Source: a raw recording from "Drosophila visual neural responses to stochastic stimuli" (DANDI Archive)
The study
The authors altered ion channel expression in single cell types of the fly's motion-detection circuit, to ask how the timing of excitatory and inhibitory inputs affects the speed tuning of motion detection. The direction-selective T4 cells receive excitation from Mi1 and Tm3, and inhibition from Mi4 and CT1.

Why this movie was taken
It is one of many recordings of input neurons in control and manipulated flies, collected to measure their responses to visual stimuli. This is a living female Drosophila with RNAi against the potassium channel slowpoke in Tm3. Two-photon imaging (930 nm) shows Tm3 neurons in the optic lobe with GCaMP6f (brighter when calcium rises). One grey panel; no structures labelled; scale not recorded; orientation may be rotated or mirrored. The clip is an excerpt (raw frames 9775-10554 of 11577), 0 to 59.69 s, 195 frames about 0.31 s apart, each averaging 4 raw frames, so faster changes are blurred. Times assume 13 Hz; the series header says 3 Hz, taken to be an error. Stimuli were used, but what was shown in this clip is not stored. Horizontal stripes or uniform flicker are probably stray stimulus light. Frames appear already motion-corrected, which can leave black margins and jumps; contrast is fixed; no bleaching correction was added. The clip was not chosen for its content and may be uneventful.

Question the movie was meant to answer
Does Tm3 calcium fluorescence change over the clip, and if so where, when and how quickly?

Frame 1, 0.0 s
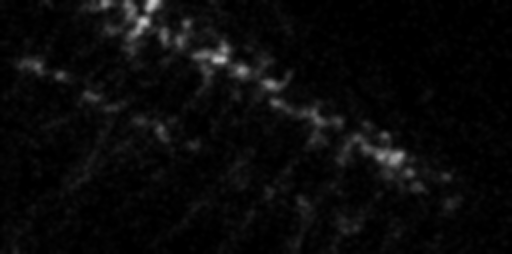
Tm3 neurons carry brightness increments through the fly's medulla. From other work, L1 releases glutamate onto Tm3 dendrites in medulla layers M1 and M5; when light rises this glutamate falls, Tm3 depolarises and its calcium climbs, although GABA receptors contribute and no single synapse accounts for the ON response [PMC6845231]. Tm3 then releases acetylcholine onto T4 dendrites in layer M10, alongside Mi1. T4 compares this fast excitation with Mi4/CT1 inhibition, so Tm3's timing helps set speed tuning. Slowpoke is a calcium-activated potassium channel that helps repolarise the membrane; knocking it down should alter how Tm3 responses decay or peak, though calcium reports this only indirectly, smoothed further by GCaMP6f kinetics.

Here, repeated Tm3 arbors line up as a beaded layer, the strongest GCaMP6f signal, with a dimmer, roughly parallel row of varicosities to one side. Thin processes run across the layers, probably axons linking arbors of the same columns. The bright row may be the M9/10 output terminals, but without labels I cannot exclude another medulla layer. Arbors differ in brightness, yet one frame cannot separate resting calcium from indicator expression, arbor density or focus. This is therefore only a starting level; whether Tm3 is responding must come from later frames.

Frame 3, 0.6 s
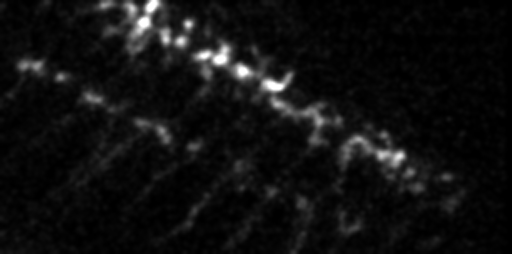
Tm3 neurons in many neighbouring columns appear to raise their calcium together. GCaMP6f in the main arbor row brightens only slightly by 0.3 s, then strongly by 0.6 s, while the dark tissue beyond the row stays dark, so stray stimulus light is an unlikely cause. The dimmer row of varicosities brightens too, which fits depolarisation spreading through whole cells and opening voltage-gated calcium channels in several arbors. The rise is largest in the middle of the main row and small in the cluster toward its far end, so columns differ in drive, indicator level or focus.

A shared cause, probably a light increment over many columns lifting L1's inhibition, would explain this synchrony, but the stimulus is unknown. Axons and arbor outlines also look sharper, so a small shift in focus may contribute; a smooth decay with arbor shapes unchanged would favour calcium. Without a control fly, slowpoke's contribution cannot be judged.

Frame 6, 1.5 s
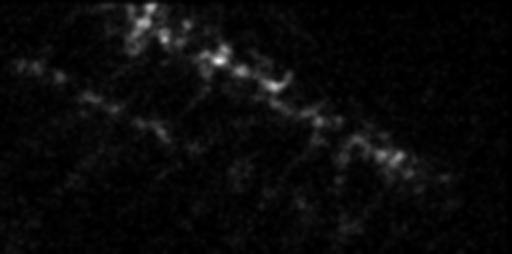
Tm3 neurons are now clearing the calcium they gained, as entry slows and pumps and exchangers remove it. GCaMP6f falls through 0.9 and 1.2 s, then drops more steeply and almost everywhere by 1.5 s, in the main arbors, the dimmer row and the axons. The main arbors largely keep their outlines, which supports a calcium transient over a focus shift, though the near-loss of the thin axons leaves some defocus possible.

The decay is not uniform. Some beads in the middle of the main row lose much of their signal by 0.9 s, while the neighbouring curved arbor and the far-end cluster hold up until about 1.2 s. Columns may therefore differ in the timing of their input or in calcium handling.

The late common drop could mean that light fell and L1's glutamate again inhibited Tm3, but this is a guess. Indicator unbinding and frame averaging also shape this decline, so it cannot be read as slow repolarisation from slowpoke loss.

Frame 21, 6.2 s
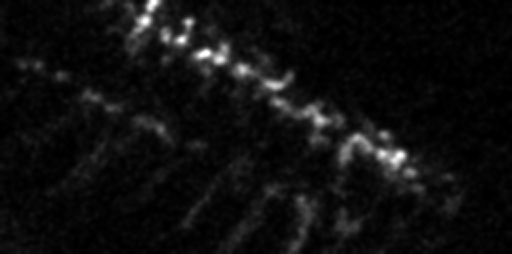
Tm3 neurons finish clearing calcium, stay quiet for several seconds, then respond together again. GCaMP6f is lower still by 2.5 s and remains low through 5.5 s, with only small fluctuations, so these slowpoke-RNAi cells are not locked in a prolonged high-calcium state. This quiet level also shows that the cells began the clip with calcium already about doubled, so the 0.6 s rise was added to activity under way.

Calcium starts up at 5.8 s, most in the far-end cluster, the arch and the axons beneath them, and by 6.2 s it is high along the whole main row, while the tissue beyond it stays dark. The curved and arch-shaped arbors brighten in place, which favours calcium entry over movement. The dimmer row and the axons also brighten, as expected if depolarisation invades the whole cell, although sharper axons again allow a small focus contribution.

The far-end cluster's small rise at 0.6 s therefore needs no low indicator expression: it started from about twice its quiet level. Its lead now suggests that its columns receive the drive about 0.3 s before the others, as a retinotopic light pattern could produce. Light increments that relieve L1 inhibition are the likeliest trigger, but two events cannot establish a stimulus rhythm.

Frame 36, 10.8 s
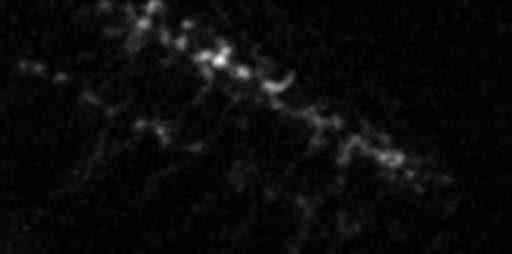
Tm3 neurons hold calcium high for about four seconds this time, then begin to clear it. GCaMP6f is near its maximum from 6.5 s, and returns to much the same level at 8.3 s and 9.2 s; the dips between, at 7.7 and 8.6 s, are only about 15%, little more than the common flicker of the quiet cells, so they are weak evidence for pauses in calcium entry. The far-end cluster is already slightly dimmer at 6.8 s but matches its own peak at 8.3 s, so columns share the drive without following it identically.

A level kept up this long implies continuing calcium entry. In a control fly of the same dataset, Tm3 calcium after a step of light lost half its rise in under a second while the light stayed on, so repeated local light changes, as from a moving or flickering pattern, would explain this plateau better than one lasting increment.

After 9.2 s calcium falls, pauses near 10.2 s, and by 10.8 s has lost about 60% of its rise. The long elevation therefore need not reflect slowpoke loss.

In one adjacent pair of beads, one dims by 8.6 s while its neighbour stays bright through 10.8 s. Its outline also changes and different fine processes come into view, so a small focus shift could mimic this local difference, but less easily the common fall.

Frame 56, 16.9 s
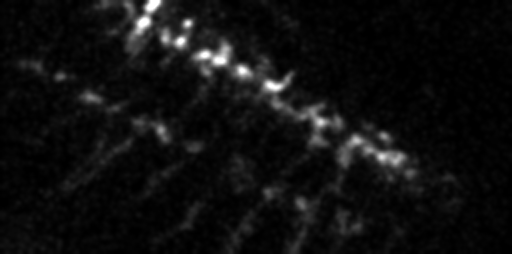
Tm3 neurons clear their calcium again, stay low for about four seconds, then mount another strong, widespread response. GCaMP6f is low by 11.7 s; at 13.8 s the far-end cluster and the arch brighten weakly and are back down by 14.2 s, perhaps a brief input to those columns.

The large response starts at 15.7 s and comes in two steps, not one climb. By 16.0 s the curved arbor, the arch, the far-end cluster and the axons beneath them are already bright, and the paired beads are about half-way up. Calcium then sags through 16.3 to 16.6 s, before a second rise at 16.9 s in which the nearer arbors, the nearer dim-row varicosities and their axons gain most. Because arbors and axons on the same side brighten together, whole columns probably depolarise at different times. Tm3 is retinotopic, so light changing at different times across visual space could do this, though a gradual focus tilt could contribute. The far-end columns also led at 5.8 s.

The bead that dimmed by 8.6 s is bright again, so its loss was reversible. The two clear onsets, at 5.8 and 15.7 s, are about ten seconds apart, but one interval cannot show a rhythm.

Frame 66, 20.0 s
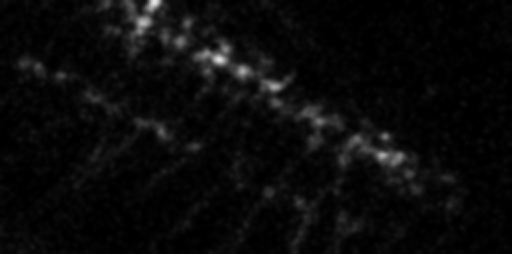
Tm3 neurons bring this response to its peak at 17.5 s, keep calcium a little lower for about two seconds, then lose a large part of it at once. GCaMP6f steps down by 18.2 s, holds roughly level with a slight recovery at 19.4 to 19.7 s, then drops by 20.0 s in the main row, the dimmer row and the axons together. If extraction alone had been acting since the peak, the decline should slow with time; instead a plateau is followed by a steep fall, so calcium entry probably continued until about 19.7 s and then weakened. Falling or absent local light increments, restoring L1's inhibition, would do this, but remain a guess.

The sag differs between columns. The curved arbor dims clearly by 18.5 s, while the paired beads beside it stay bright until 19.7 s. Waning drive, adaptation or calcium-channel inactivation could each contribute. Arbors keep their outlines through the final drop, favouring calcium loss over defocus, although the visible fine axons shift somewhat between frames.

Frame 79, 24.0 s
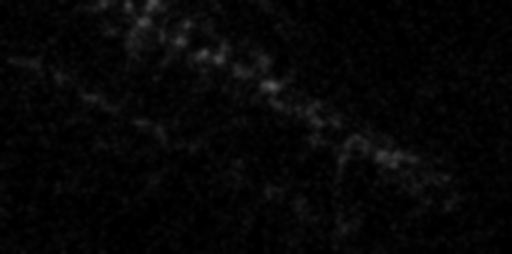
Tm3 neurons hold a partly elevated calcium level for about a second and a half before clearing it, so the drop at 20.0 s was a step down within the response. GCaMP6f climbs again to a small peak at 20.9 s in the nearer and middle arbors; the curved arbor then shines brighter than at any time since 17.8 s, so calcium entry probably resumed there. The far-end cluster does not share this rise and is clearly dimmer by 21.2 s, along with the axons beneath it. Those columns also rose first at 16.0 s, so they may receive both the onset and the end of drive earlier, as retinotopic input could produce, though a focus tilt remains possible.

By 22.2 s calcium has fallen in both rows and the axons, unevenly: one of the paired beads is still bright at 21.5 s, and the arch flickers up at 21.8 s. It then stays low apart from a weak fluctuation near 23.4 s. By 24.0 s most arbors are near their quiet level, still in place, which favours calcium clearance. These slowpoke-RNAi cells again recover within a second or two once the drive apparently ends.

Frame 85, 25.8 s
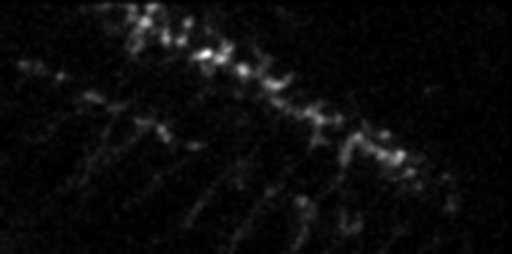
Tm3 neurons begin another widespread response after about three quiet seconds. GCaMP6f stays low through 25.2 s, apart from a small rise at 24.6 s in the middle arbors and some axons that is gone by 24.9 s, too brief to separate from focus flicker. Calcium then climbs along the whole main row at 25.5 s and further by 25.8 s, so entry is still outpacing extraction.

This time the nearer arbors, middle arbors and far-end cluster rise within the same frame, unlike the far-end-first onset near 16 s. Column order is therefore not a fixed property of these cells; it more likely follows the light pattern reaching each column, probably through L1. Paired beads and the curved arbor brighten in place, favouring calcium entry. The dimmer row and axons become clear mainly at 25.8 s, but their weaker signal may simply cross visibility later, and sharper axons again allow some focus contribution.

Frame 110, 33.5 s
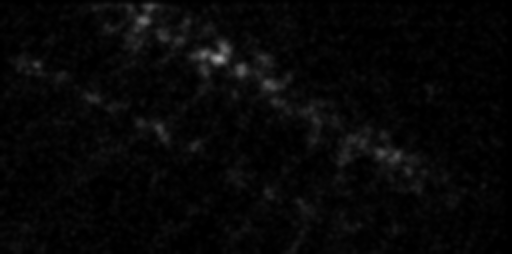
Tm3 neurons let calcium sag by 27.1 s, then take it up in three further waves, the last ending in a band of middle columns. GCaMP6f recovers along the main row from 27.4 s and peaks at 28.0 s and 29.5 s in nearly all columns, with dips at 28.6 and 29.8 s that remove about half of the rise. These dips are well beyond the common flicker of the quiet cells and the arbors keep their places, so calcium entry probably weakened and resumed.

The third wave, at 30.8 s, is already strongest in the middle. By 31.1 s the nearer arbors and far-end cluster have dimmed, yet the paired beads, neighbouring bead and curved arbor stay at or near their brightest. A fine process below the paired beads and a dimmer-row varicosity also stand out then, so activity probably spans whole columns. Bright middle columns between two fading ends are hard to explain by a simple focus tilt. They fit retinotopic drive, perhaps light changes persisting in one strip of visual space, though local adaptation could contribute.

Those same arbors lose most of their signal by 32.3 s, so even the strongest local response clears within about 1.2 s. The paired beads recover slightly at 32.6 s and fade again by 33.5 s, too little to call a new response.

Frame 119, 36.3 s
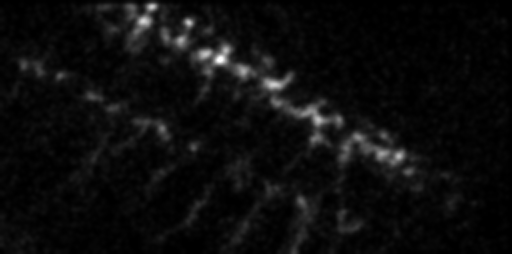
Tm3 neurons stay near their quiet level for about three seconds after the last response, then take up calcium together in another widespread response. At 34.5 s the curved arbor brightens slightly, but by no more than arbors often fluctuate at rest and without the dimmer row, so I would not read it as input to those columns; all are low again by 35.4 s.

The full response is fast. Calcium is still low at 35.7 s, is rising in every column at 36.0 s, first and most in one of the paired beads, and by 36.3 s the nearer arbors, paired beads, curved arbor and far-end cluster are all bright, along with the dimmer row and many axons. This near-simultaneous start, without a clear lead at the far end, suggests drive reaching many columns at once. Light increments relieving L1's inhibition remain the likeliest cause, though the sharper axons allow a focus contribution.

The paired beads and curved arbor, active longest last time, again respond strongly, so any adaptation there has largely recovered within about four seconds.

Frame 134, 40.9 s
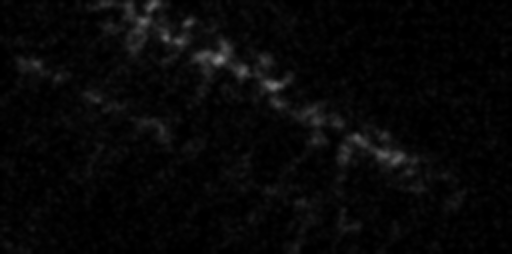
Tm3 neurons keep calcium high for about four seconds, then lose it together. GCaMP6f still climbs in the paired beads after 36.3 s, and the nearer arbors and far-end cluster are brightest near 37.8 s. By 38.8 s the far-end cluster, the arbors next to it and the curved arbor have dimmed, while the nearer arbors and one of the paired beads stay bright, so drive or adaptation differs between columns in the middle of the response.

This difference does not last to the end. At 39.7 s calcium rises again in both rows and the axons, most in the curved arbor, which nearly doubles from its 38.8 s level and reaches its brightest of this response. All columns then dip at 40.0 s, partly recover at 40.3 s and fall steeply at 40.6 and 40.9 s. Far-end, middle and nearer arbors, varicosities and axons pass the half-way point within about a third of a second of each other, which points to a common loss of drive.

By 40.9 s both rows have dimmed sharply with main-arbor outlines in place, favouring calcium clearance over defocus. Slight residual signal in the main row suggests clearance is not quite complete.

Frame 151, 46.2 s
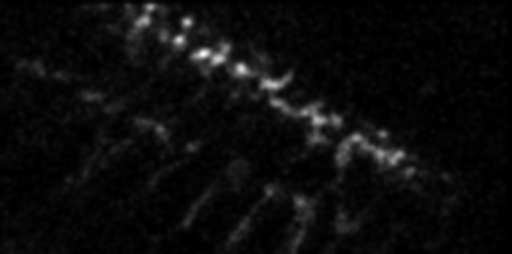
Tm3 neurons finish clearing calcium within about half a second, stay near their quiet level for four seconds, then mount another widespread response. GCaMP6f is as low at 41.5 s as at any time in this pause, so these slowpoke-RNAi cells show no slow calcium tail after the drive ends.

A small, brief rise then passes across the row: at 42.5 s the paired beads, neighbouring bead and arbors beyond the curved arbor brighten a little, and at 42.8 s they fade while the far-end cluster, the arch and the axons beneath rise to nearly twice their quiet level. This falls by 43.1 s, with a weaker repeat in the far-end cluster at 44.3 s. The shift from middle to far-end columns within a third of a second suggests small local inputs, since a single focus change would not easily produce it.

From 45.5 s, and steeply by 46.2 s, calcium rises along the whole main row, most in the paired beads and their neighbours, with weaker gains in the dimmer row and clear axons. Renewed light increments over many columns are the likely cause. However, a faint varicosity beside the curved arbor barely brightens, and outlines sharpen, so some focus shift probably adds to the rise.

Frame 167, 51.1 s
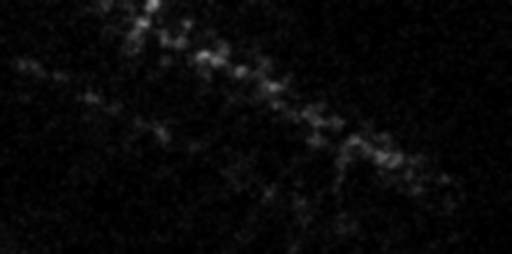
Tm3 neurons sustain this response for about five seconds in two waves of calcium, then lose most of it within a second. GCaMP6f has two similar peaks at 47.1 and 48.0 s, then sags along the main row until 48.9 s, giving up about 60% of its rise, and recovers at 49.5 s in the paired beads, neighbouring bead and curved arbor, which keep their places. Falling calcium cannot rebound by extraction alone, and this sag is far larger than the common flicker of the quiet cells, so entry probably weakened and then resumed. Changing light is a likely reason, but channel or circuit dynamics could also do it.

The waves are not equal across columns. The far-end cluster recovers only partly at 49.5 s and comes close to its earlier peak at 50.5 s, while the nearest arbors, modest in the first wave, reach their brightest at 50.2 to 50.5 s. The nearer columns therefore gain relatively more from the late drive, as input moving over the retinotopic map could produce.

All columns nevertheless end together: by 51.1 s both rows have dimmed and the axons are almost lost, probably as L1 inhibition returns.

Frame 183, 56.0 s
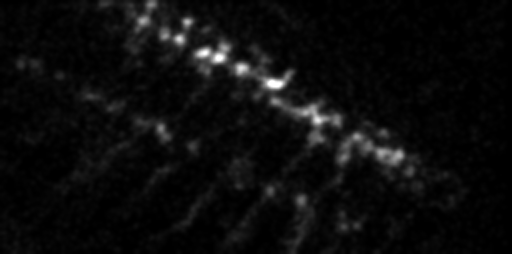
Tm3 neurons finish clearing calcium by 52.0 s, stay low for about three seconds, then respond together again. One small group of arbors breaks the pause: GCaMP6f in the curved arbor climbs from 52.3 s to a peak at 53.2 s, more than half as bright as its full responses, and falls back by 53.8 s. The neighbouring bead and axons below rise weakly, while the far-end cluster, the nearer arbors and one of the paired beads stay quiet. This lasted about a second and was confined to a few columns, so a local input is more likely than a focus change.

The full response starts abruptly at 55.4 s in the far-end cluster, the arch, the arbors next to them and the curved arbor, with their axons, while the nearest arbors remain at their quiet level. After a brief dip at 55.7 s calcium climbs by 56.0 s in the paired beads and neighbouring bead. The nearest arbors and outer dim-row varicosities still lag. Drive therefore seems to spread from far-end to nearer columns over about half a second, as at 16.0 s, though focus could add to the difference between layers.

The major onsets, near 5.8, 15.7, 25.5, 36.0, 45.8 and 55.4 s, are about ten seconds apart. A repeating stimulus is now likely, and the 0.6 s rise may be a late wave of a response begun before the clip.

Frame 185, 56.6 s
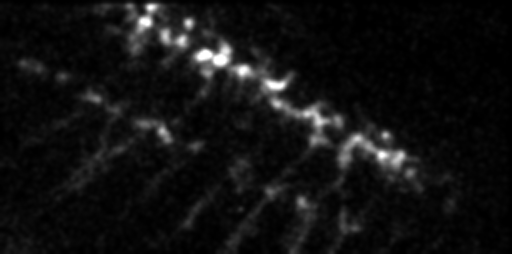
Tm3 neurons extend this response into the columns that lagged at 56.0 s and deepen it in most others, so nearly the whole visible row is now high in calcium. GCaMP6f gains most between 56.3 and 56.6 s in the nearest arbors, the paired beads and the nearer dim-row varicosities, and by a similar proportion in the far-end cluster and the arch; the curved arbor only returns to its 56.0 s level. The nearer columns therefore catch up within about 0.6 s, much as they did between 16.0 and 16.9 s, while drive to the far end also strengthens. Later light at the nearer retinotopic positions, relieving L1 inhibition later, could explain the lag.

The rise is not smooth: the neighbouring bead and the curved arbor dim slightly at 56.3 s, just as a fine process beneath the paired beads and forked axons on the nearer side come into view. Those opposite changes suggest a small focus shift, so the dip is weak evidence for a pause in calcium entry. Still, the later gain spans both rows with main-arbor outlines largely kept, favouring a real calcium rise.

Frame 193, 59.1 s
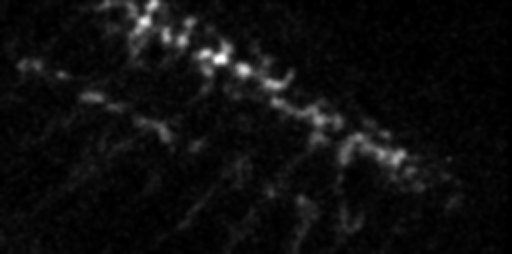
Tm3 neurons keep calcium high across nearly all columns for about two seconds, then lose part of it quickly. GCaMP6f peaks at 56.9 s, dips along the main row at 57.5 s and returns through 57.8 to 58.2 s in the paired beads, neighbouring bead and nearest arbors. The axons and the dimmer row's far varicosities do not dip with them, and outlines soften slightly, so a small focus shift could account for much of the dip; a brief pause in calcium entry is possible but not secure.

By 58.8 s calcium falls in the curved arbor, far-end cluster and axons, and remains low there at 59.1 s. One of the paired beads dims much more than its partner, as at 8.6 s, so the two may differ in drive, calcium handling or focus. Main arbors keep their places and the nearer dim-row varicosities stay distinct, so focus loss alone is unlikely.

Drive has probably weakened, perhaps as L1 inhibition returned. Yet calcium is still well above its quiet level, and earlier sags at a similar stage rebounded, so this need not be the end of the response.

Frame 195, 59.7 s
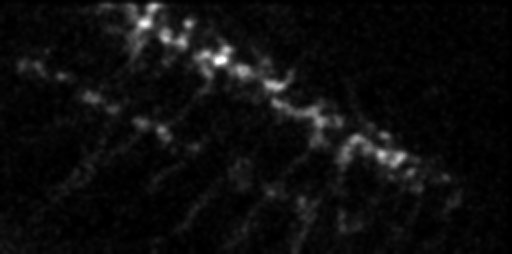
Tm3 neurons hold calcium at a partly elevated level as the clip ends, so the fall at 58.8 s was again a step down, and calcium entry probably still roughly balances extraction. GCaMP6f recovers by about a fifth at 59.4 s in both rows, the far-end cluster and the axons, then slips back by 59.7 s. The curved arbor and neighbouring bead change more than the brighter paired bead, and the neighbouring bead broadens as it dims. A change this brief and this small is close to the common flicker of the quiet cells, so a small focus shift could explain much of it.

A thin process runs from below the paired beads toward a nearer dim-row varicosity, supporting the idea that one cell's arbors contribute to both rows.

This response is about four seconds old, and earlier complete ones lasted roughly five to six, so its end is not captured. Over the minute, Tm3 calcium rose widely about every 10 s and cleared between responses, probably following a repeated stimulus. A control fly in the same dataset shows bouts of similar length and spacing, so this pattern does not require slowpoke loss; a finer effect cannot be judged without matched stimuli.

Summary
Tm3 neurons signal brightness increments to T4. From other work, rising light reduces L1's glutamate release, and through glutamate- and GABA-gated inhibition spread over several synapses Tm3 depolarises and takes up calcium [PMC6845231]; it releases acetylcholine, and pumps and exchangers restore resting calcium.

Here, slowpoke-RNAi Tm3 cells repeatedly raised calcium across most visible columns. They entered the clip with calcium already raised, peaked at 0.6 s and had largely cleared by 1.5 to 2.2 s. Larger responses began near 5.8, 15.7, 25.5, 36.0, 45.8 and 55.4 s, about every 10 s, so a repeating stimulus is likely, though its content is unknown. Each complete response lasted roughly five to six seconds, with sags and recoveries, then GCaMP6f returned to a quiet level. Peaks showed no steady decline over the minute. Main arbors, dimmer-row varicosities and axons mostly changed together, which fits depolarisation of whole cells. At 59.7 s calcium was still elevated, so the last response is incomplete.

In the dataset's control fly, Tm3 calcium after a light step lost half its rise in under a second while the light stayed on. A five-second plateau is therefore better explained by repeated local light changes, such as a moving or flickering pattern, than by one lasting increment. The same control also shows bouts of similar length about 10 s apart, so the pattern itself does not require slowpoke loss.

Small focus shifts probably altered fine processes and added a common flicker of about 10%, but arbors mostly kept their places while their signal changed three- to fourfold.

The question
Yes: Tm3 calcium fluorescence changes, strongly and repeatedly. It changes most in the main arbor row, more weakly in the dimmer row and axons, while the tissue beyond the row stays dark. Steep rises took about 0.3 to 1 s (0.3–0.6, 5.5–6.2, 35.7–36.3, 45.2–46.2 s); final falls took about 1 to 1.5 s (30.8–32.3, 40.3–41.2, 50.5–51.7 s), without a slow tail.

The movie answers where and when clearly, but how quickly only partly, because averaging and GCaMP6f kinetics smooth fast changes and focus shifts add uncertainty. It cannot show the cause or slowpoke's effect without stimulus records and matched controls.

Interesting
1. Column timing varied between responses. Far-end columns led at 5.8, 16.0 and 55.4 s, columns rose nearly together at 25.5 and 36.0 s, and middle columns outlasted both ends at 31.1 s. Retinotopic light patterns probably explain this; moderate confidence, since focus tilt could contribute to some cases. Test by mapping each column's receptive field and aligning responses to the stimulus, with a calcium-independent marker.

2. Calcium sagged and rebounded within responses, most clearly at 28.0 to 29.5 s and 48.0 to 49.5 s, where a third to two fifths of the signal was lost and regained. Renewed entry is likely there, moderate confidence; smaller dips, as at 7.7 or 57.5 s, could be focus. The source is unknown: changing light, or channel or circuit dynamics. Test with constant light steps and voltage imaging in control and slowpoke-RNAi flies.

3. Small local rises occurred between responses. The curved arbor rose alone for about a second around 53.2 s, to more than half its full response; a weaker rise touched middle columns at 42.5 s and far-end columns at 42.8 s, and the far end flickered up for one frame at 13.8 s. They could be local input or spontaneous activity; moderate confidence for 53.2 s, low for the others. Test by recording in darkness with volumetric imaging and a stable reference marker.

